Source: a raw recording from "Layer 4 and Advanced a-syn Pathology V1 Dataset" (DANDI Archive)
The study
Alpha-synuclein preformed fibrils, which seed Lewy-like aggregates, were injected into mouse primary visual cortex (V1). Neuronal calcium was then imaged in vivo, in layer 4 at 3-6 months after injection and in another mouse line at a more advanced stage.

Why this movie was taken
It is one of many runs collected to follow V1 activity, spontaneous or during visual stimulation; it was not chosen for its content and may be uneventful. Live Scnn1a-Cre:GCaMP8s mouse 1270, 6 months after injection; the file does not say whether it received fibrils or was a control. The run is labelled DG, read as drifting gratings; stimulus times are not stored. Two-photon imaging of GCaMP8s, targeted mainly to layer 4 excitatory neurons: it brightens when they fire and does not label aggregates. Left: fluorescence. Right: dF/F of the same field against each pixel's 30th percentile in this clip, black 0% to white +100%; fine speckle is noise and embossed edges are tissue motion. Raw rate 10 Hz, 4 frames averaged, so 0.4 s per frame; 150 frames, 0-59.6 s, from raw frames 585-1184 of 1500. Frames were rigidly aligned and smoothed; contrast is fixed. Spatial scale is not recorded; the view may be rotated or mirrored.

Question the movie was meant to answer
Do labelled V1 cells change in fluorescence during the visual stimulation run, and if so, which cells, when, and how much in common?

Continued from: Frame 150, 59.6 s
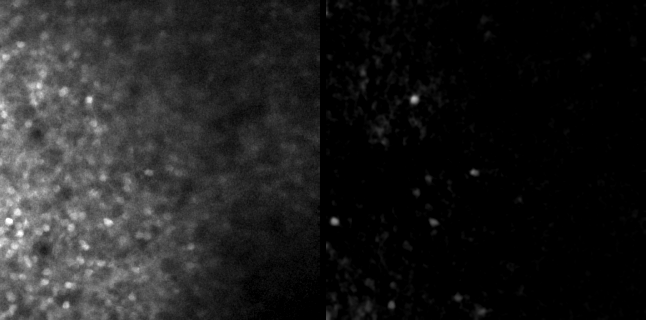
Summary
Layer 4 excitatory neurons receive thalamic input, amplify it through local recurrence and pass it to layer 2/3; GCaMP8s reports the calcium that enters as they spike. Over the minute the network alternated between sparse firing and shared active states lasting about one to a few seconds. Signal between somata, probably dendrites, axons and out-of-focus cells, peaked near 2.8, 6.4, 10.0, 14.4, 18.4, 26.4, 30.8, 42.4, 46.8, 54.4 and 58.4 s, an irregularly strong but regularly spaced series with a period of 4.0 s.

Different small sets of neurons led these states: two lower dense-flank sites at 13.6-14.0 s, an upper pair at 20.4-20.8 s, a high-flank and a lower dense-flank neuron by 27.6 s, and a lower-edge cell around 44.8 s. Some leaders stayed bright for seconds, implying repeated spiking, then faded as firing probably slowed. Shared input filtered by tuning, recurrence and inhibition would explain this. GCaMP8s is fast enough for abrupt shared falls, but those at 12.0, 32.4 and 48.0 s dimmed all tissue almost proportionally, so focus or light changes may contribute.

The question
The movie answers partly. Labelled neurons clearly change: the lower dense-flank sites are intense at 14.0 s, whereas other cells are strong at 27.6, 44.8 and 58.8 s. The whole field also rises together, by more than a quarter at 18.4 s, but strong responses remain confined to few cells with staggered onsets (17.2-18.4 and 41.6-43.2 s) and separate declines. Activity is therefore partly common and largely cell-specific.

The common part carries a visual-run signature. Its 4.0 s period holds 22% of the fluctuation in mean fluorescence left after slow drift is removed. The same period is prominent in a grating run of another mouse (28%) and present, more weakly, in a second run of this mouse (12%) and in a third mouse (7%, not significant), but negligible in two spontaneous runs (1-4%). Gratings shown on a regular cycle are the likeliest cause; in layer 2/3, neuropil responds to gratings more reliably than single cells do (PMC5519560). Stimulus times are missing, so no rise or cell can be tied to a particular grating, and arousal and optics may add to it. The unknown treatment prevents any conclusion about alpha-synuclein.

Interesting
1. Neurons recur in partial sets. An upper-flank, a mid-field and a mid-flank cell strong at 42.4-42.8 s are active together again at 58.8 s, while the lower-edge leader is much weaker; the lower dense-flank neuron leads at 13.6 s and again from 25.2 s. Most sets otherwise overlap little. This could reflect recurrent ensembles or repeats of a similar grating. Recurrence is fairly certain; the ensemble is not. Compare coactivity with shuffled traces over the full run, with stimulus identity.

2. The shared signal follows the 4 s rhythm while single cells do not, and selective firing can precede the shared signal (17.2-18.4 s) or outlast it (20.8-23.6 s). Any one grating may drive the summed input to the circuit every cycle but suit only a few cells. I am fairly sure of the rhythm and the order, not the cause. Test with stimulus and pupil records, neuropil correction, faster imaging and holographic stimulation of early cells.

3. Adjoining neurons exchange the lead (36.0-38.8 and 43.2-44.0 s; only marginally at 26.4-27.2 s). They may differ in tuning or inhibit each other through interneurons. Separate timing is moderately sure, since motion can mix neighbours; inhibition is speculative. Test with volumetric imaging, tuning maps and single-cell stimulation.

